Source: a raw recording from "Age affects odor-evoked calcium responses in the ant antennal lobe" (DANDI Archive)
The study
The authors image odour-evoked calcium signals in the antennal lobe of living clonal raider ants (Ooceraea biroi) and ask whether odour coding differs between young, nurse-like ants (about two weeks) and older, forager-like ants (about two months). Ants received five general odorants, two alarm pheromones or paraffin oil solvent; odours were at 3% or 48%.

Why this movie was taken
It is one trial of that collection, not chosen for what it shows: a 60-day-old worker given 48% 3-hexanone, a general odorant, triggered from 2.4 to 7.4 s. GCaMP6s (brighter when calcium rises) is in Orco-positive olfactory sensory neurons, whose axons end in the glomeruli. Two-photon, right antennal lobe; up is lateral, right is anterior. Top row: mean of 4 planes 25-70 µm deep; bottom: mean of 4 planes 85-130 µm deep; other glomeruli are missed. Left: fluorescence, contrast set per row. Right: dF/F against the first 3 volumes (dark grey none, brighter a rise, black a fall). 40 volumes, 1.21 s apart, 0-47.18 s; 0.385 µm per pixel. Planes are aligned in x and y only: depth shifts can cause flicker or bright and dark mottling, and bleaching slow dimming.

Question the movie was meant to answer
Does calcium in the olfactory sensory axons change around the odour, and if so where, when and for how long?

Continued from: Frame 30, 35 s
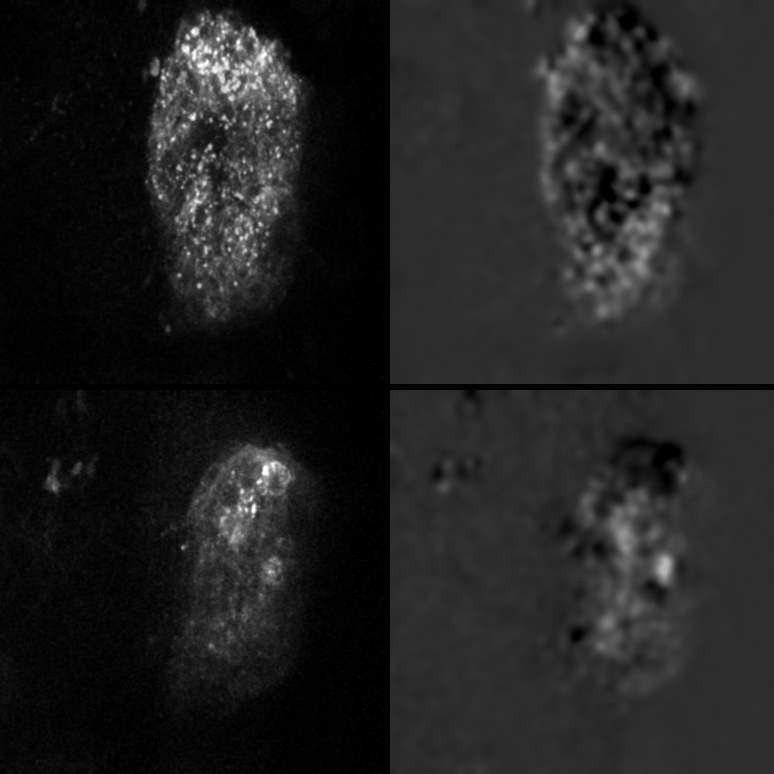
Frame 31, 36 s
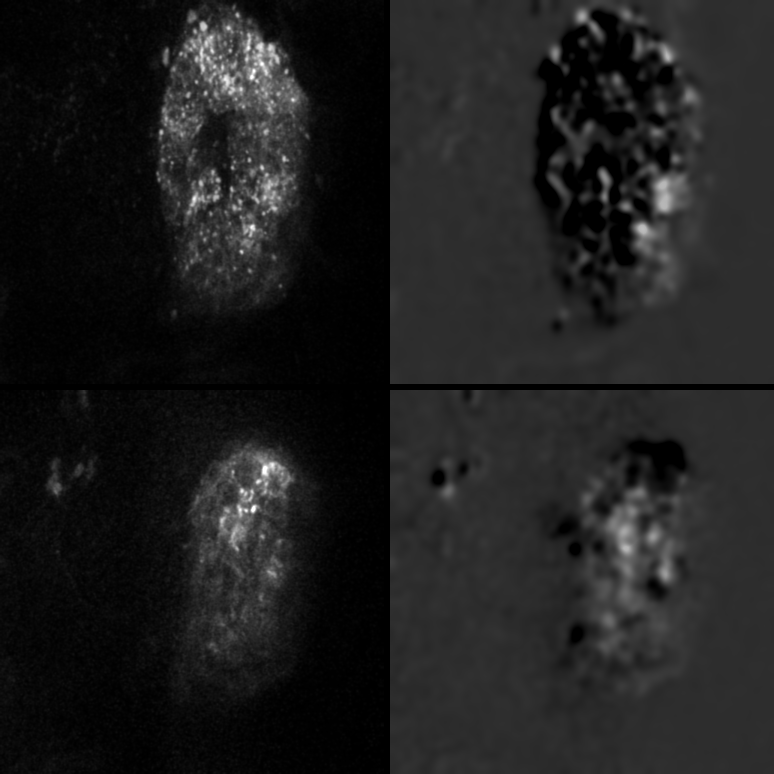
The antennal lobe makes one of its largest movements of the trial, so this volume says little about calcium in the sensory axons. In the shallow lobe, the posterior edge moves about 3.5 µm anteriorly and the dim core sharpens, while dF/F falls along the posterior margin and across much of the interior. The medial rises seen at 35 s largely vanish. This resembles the 1 s displacement but is about half as large, and neither inhibition nor bleaching would shift the outline within one volume. A compact anterior rise lies where a shallow patch had faded to below 30%. About 29 s after the odour trigger ended, its jump within this one volume is better explained by puncta displaced into the planes than by renewed firing.

The deep lobe is disturbed too: the lateral-anterior ring blurs, and the anterior glomerulus loses its distinct rosette and about a third of its dF/F. That abrupt loss is probably mostly displacement, not silenced axons. The lateral patch stays raised, though mottled, so some lasting calcium elevation there remains plausible.

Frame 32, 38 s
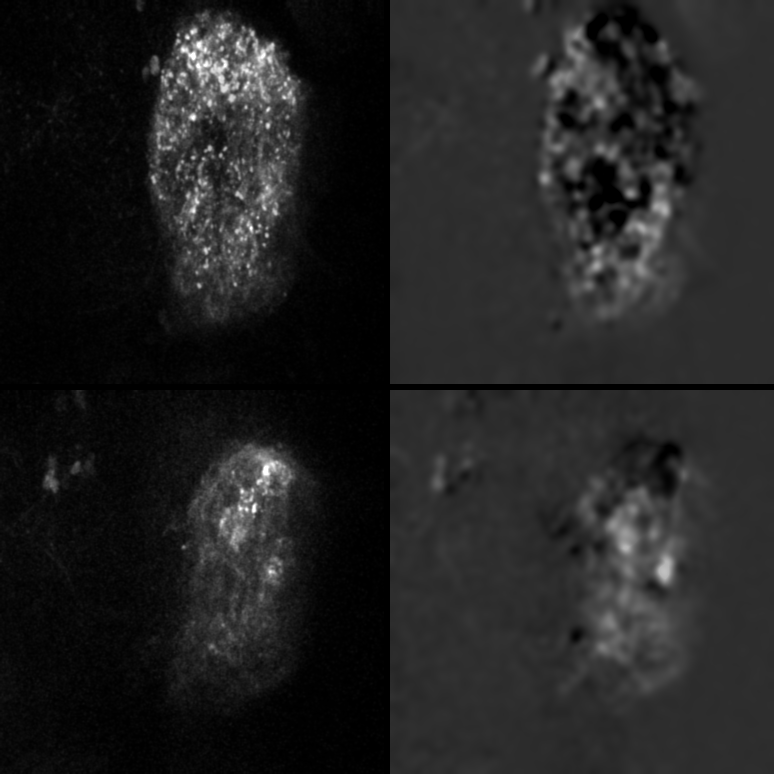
The antennal lobe has swung back, and the deep anterior glomerulus recovers with it, so its sensory axons had not fallen silent at 36 s. Within one volume its rosette of puncta returns and dF/F refills a compact patch there. Fresh firing about 30 s after the odour trigger ended could also raise calcium, but recovery in step with the whole lobe favours terminals returning to the imaged planes. The lateral patch is raised in both positions, and the posterior-medial one is clearer again. Some lasting calcium elevation therefore remains plausible, probably from slow clearance or residual 3-hexanone, although depth still affects how bright each patch looks.

The shallow lobe widens posteriorly and its core blurs. The posterior-margin dip gives way to a faint rise, and the compact anterior rise seen at 36 s drops by nearly half and breaks into a band along the anterior-medial side. Its sudden gain was therefore probably displaced puncta, as suspected. The dip medial to the core persists, but it has tracked earlier shifts and is not good evidence of inhibition.

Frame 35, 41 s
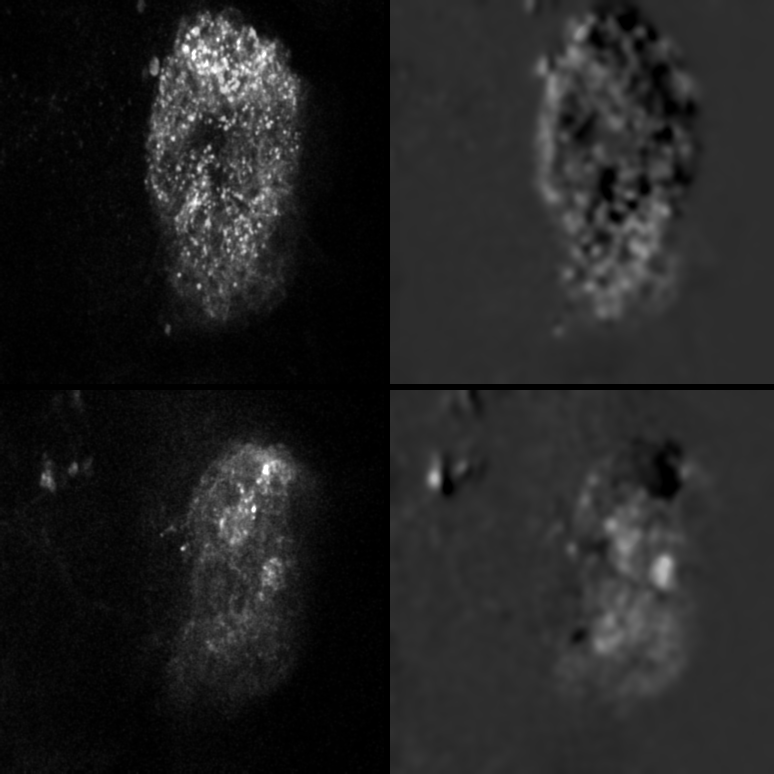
The antennal lobe drifts gradually posteriorly and probably in depth, and the sensory axons show no new response. From 39 to 41 s the shallow dF/F builds a continuous rise along the posterior margin, while the dip medial to the dim core shrinks volume by volume. A small labelled structure outside the medial end changes from a dip to a rise, and those posterior to the deep lobe form a stronger bright-dark pair. Because structures outside the lobe change too, displacement explains this better than inhibition lifting inside it. The slow slide could be tissue relaxing after the jolt at 36 s.

About 34 s after the odour trigger ended, the deep anterior glomerulus stays raised and its patch becomes rounder, while the lateral one loses about a quarter of its rise from 39 to 41 s. The shallow lobe is again close to its 23 s position. Compared with that volume, the lateral glomerulus holds less than half its signal and the anterior one about two thirds, so the anterior response still fades more slowly.

The anterior rosette also shows a larger cluster of terminals, so part of its dF/F probably reflects a fuller cut through the glomerulus rather than lasting calcium. The dip at the lateral-anterior ring keeps deepening slowly, as it has through earlier positions.

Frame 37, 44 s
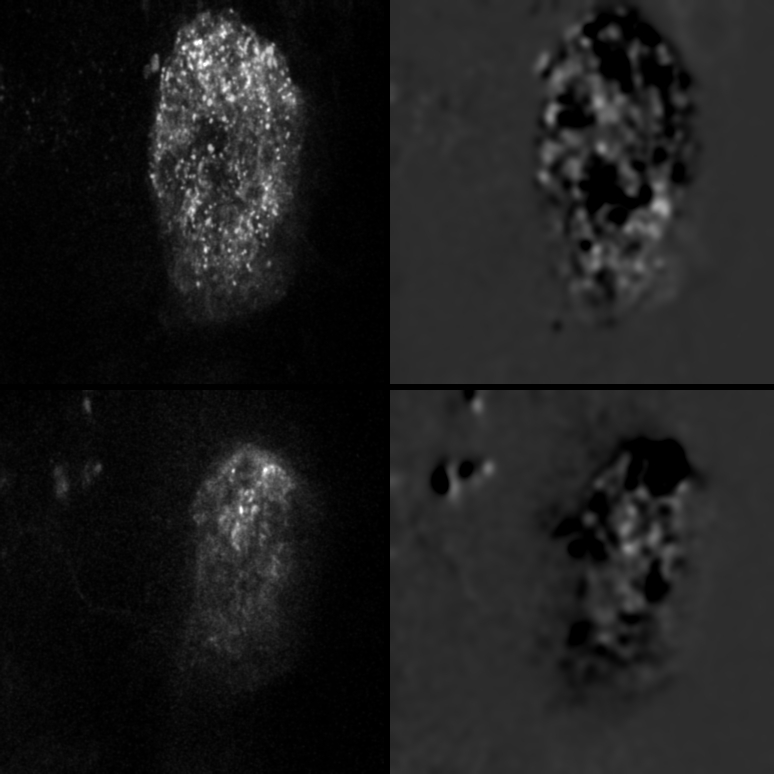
The antennal lobe jolts again, more strongly at depth than at 36 s, and for now the sensory axons' calcium cannot be read. At 42 s the anterior and lateral deep glomeruli were still raised, almost unchanged from 41 s. Within one volume the anterior rosette then nearly disappears and its dF/F flips from the strongest rise to near zero, with a dip on its medial side. Axons falling silent should return terminals toward rest, not abruptly below it, so the glomerulus has probably left the imaged planes.

Labelled structures posterior to the lobe reverse their bright-dark pairs, a thin fibre there becomes clearer, and dips spread along the deep posterior margin and lateral-anterior end. The shallow posterior edge moves anteriorly by less than 1 µm, far less than at 36 s, but the shallow lobe dims broadly and the dip medial to the core widens. Such widespread changes, including outside the lobe, argue against inhibition and point to a shift mainly in depth.

The lateral glomerulus keeps a mottled rise about 36 s after the odour trigger ended, compatible with residual calcium but not proof of it, because displaced puncta could look the same.

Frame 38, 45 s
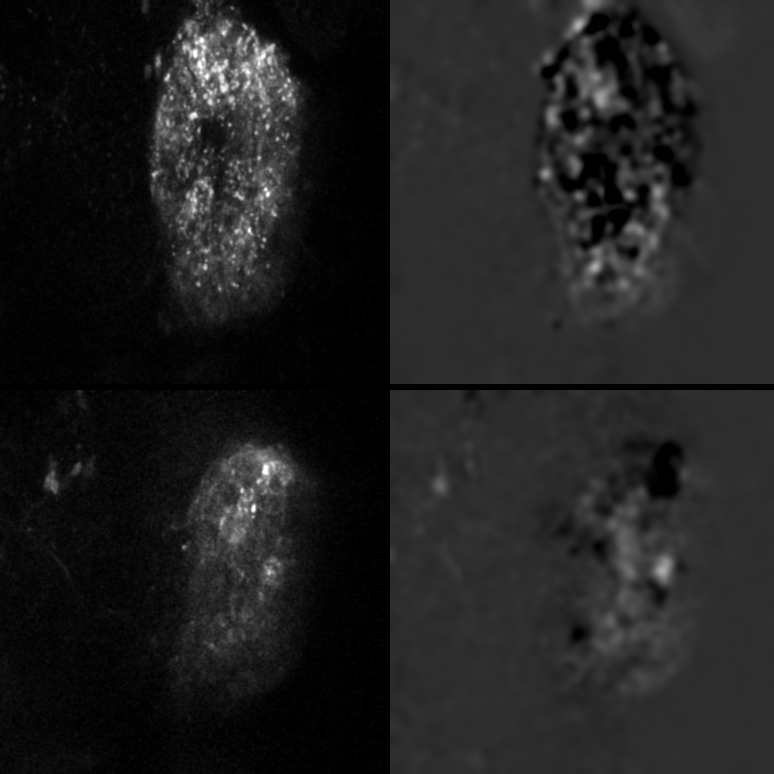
The deep anterior glomerulus returns to the imaged planes, confirming that its sensory axons had not abruptly lost calcium at 44 s. Its rosette reappears and dF/F climbs back to a compact rise within one volume, while the dips along the deep posterior margin shrink and the bright-dark pairs posterior to the lobe largely disappear. A dip still borders the rosette medially, so the return is incomplete.

About 38 s after the odour trigger ended, the lateral glomerulus changes from mottled to a smoother rise of similar strength that merges with a central haze. Slowly clearing calcium could remain there, but a different cut through the terminals could also contribute.

The shallow lobe has not recovered. Its dim core darkens and sharpens, a rosette reappears beside it much as at 1 s, and labelled structures emerge just beyond the lateral tip, while dips spread through the interior. Probably the brain is tilting or deforming, so the two depths are displaced differently; inhibition would not bring new structures into view.

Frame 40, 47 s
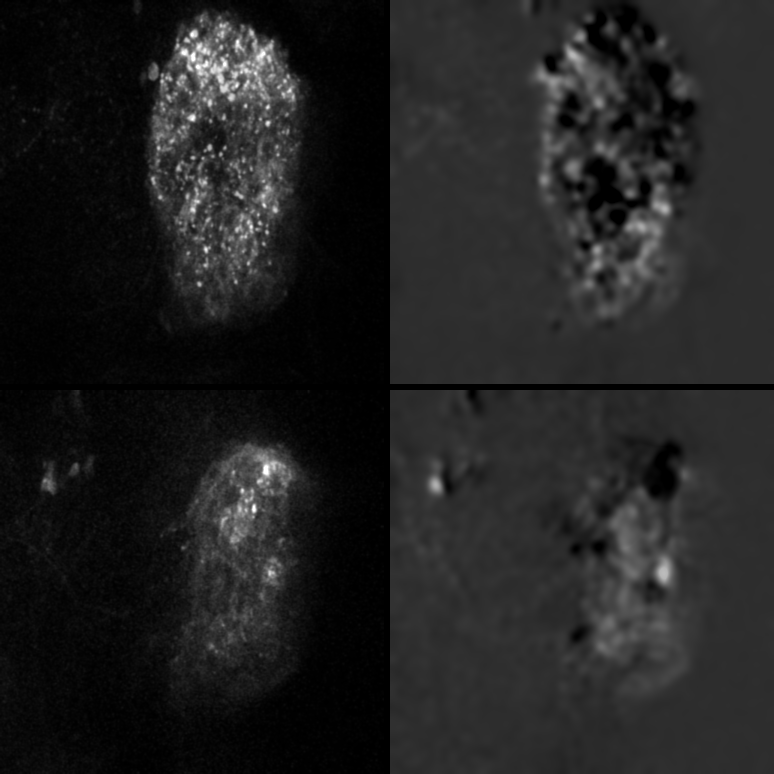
The antennal lobe settles partway back after the jolt, and its sensory axons give no sign of a new response. By 46 s the shallow posterior margin regains a continuous dF/F rise, the rosette beside the dim core breaks up and the structures beyond the lateral tip fade. All of this then largely holds at 47 s, as expected if tissue returned in depth and stayed there.

In the deep lobe, the lateral glomerulus regains a modest rise, so its low values at 44-45 s were probably partly displacement rather than calcium clearance. The anterior glomerulus stays compactly raised. Both remain above baseline about 40 s after the odour trigger ended, at roughly a fifth and a little under half of their peaks, but the bright-dark pair posterior to the lobe strengthens again, so how much is lasting calcium cannot be told.

Across the trial, the most secure response is the deep, glomerulus-sized rise that built during odour, peaked about 3 s after the trigger ended and faded over tens of seconds, most slowly in the anterior glomerulus. A shallow anterior patch rose and fell with it and is probably a response too, although movement disturbs it. The response's true end remains unresolved.

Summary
Odour opens receptor-Orco channels in the ant's antenna. Spikes then bring calcium into axon terminals in the antennal lobe, where GCaMP6s reports it. Before odour (0-2 s) the lobe moved but showed no convincing firing. Tentative rises appeared in the deep lobe at 5 s. By 7 s calcium had climbed in three glomerulus-sized patches (lateral, anterior and posterior-medial) while the deep outline stayed nearly still. Further patches joined at about 8 s, after the trigger ended at 7.4 s, and a shallow anterior patch rose in step.

Most patches peaked at about 10 s and then faded slowly. The lateral and posterior-medial glomeruli fell to half by about 25 s, the anterior one only by about 33 s. Residual odour or slow calcium clearance probably sustained the response.

Brain movement at 24, 28, 33, 35-36 and 44 s altered which terminals were imaged. The anterior glomerulus dimmed at 36 s, nearly vanished at 44 s and returned with the tissue each time. Some deep rises remained at 47 s, but their cause is uncertain.

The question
Largely answered. Calcium in the sensory axons rises around the odour in the deep planes, most securely in the lateral, anterior and posterior-medial glomeruli, with weaker patches beside and between them. The rise is tentative at 5 s, clear at 7 s, broadest at 8-11 s and still strong at 21 s. The 10 s volume, compared with 0 s, shows it best. A second 3-hexanone trial in the same ant gives a similar deep pattern and again rises at the shallow anterior site, where the tissue was then steadier. A shallow response is therefore probable; the mottling elsewhere in the shallow lobe is mostly movement.

The end is unresolved. When the lobe returns to nearly the same position, at 21, 28, 35 and 41 s, the lateral glomerulus is lower each time, so the decay is real. Rises at 47 s may include displacement. No solvent trial was available, but when the same ant received 4-methyl-3-heptanol, only a patch at the anterior site clearly rose before large movements began; the lateral and posterior-medial sites stayed flat. Air flow or solvent is therefore unlikely to explain those two. The anterior glomerulus may be broadly tuned, and a solvent effect is not excluded for it.

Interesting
1. The anterior deep glomerulus outlasts the others: at 21 s it holds over 80% of its peak, the lateral and posterior-medial ones about two thirds. In the second trial an anterior patch was again the slowest of the main ones. Receptor affinity or calcium extrusion may differ; in flies, calcium in the terminals outlasts the electrical response to intense odour (PMC4994068). I am fairly confident in the difference, not its cause. Lower doses, a measured odour time course and depth-corrected volumes would help.

2. Label in the lateral-anterior ring is concentrated at its rim, whereas the responding lateral patch looks filled. In hornets, sensory axons from one type of sensillum enter the outer rim of their glomeruli (PMC5469875), so glomeruli here may differ in internal layout, or the planes may cut them differently. After a weak rise the ring also dims to about a fifth or more below rest, and it does so in the second trial too. Bleaching, drift or lowered resting calcium could cause this. Confidence is low; high-resolution stacks and a calcium-insensitive marker would test it.

3. The lobe jolts repeatedly. At 28 and 35 s it returns to nearly the position held before 24 s, while the jolts at 1, 36 and 44 s differ in size and depth. I am confident of movement, but not its source. Muscle contraction or haemolymph pumping are guesses, and whether odour affects them is unknown. Video of the body, muscle recordings and solvent trials would test this.

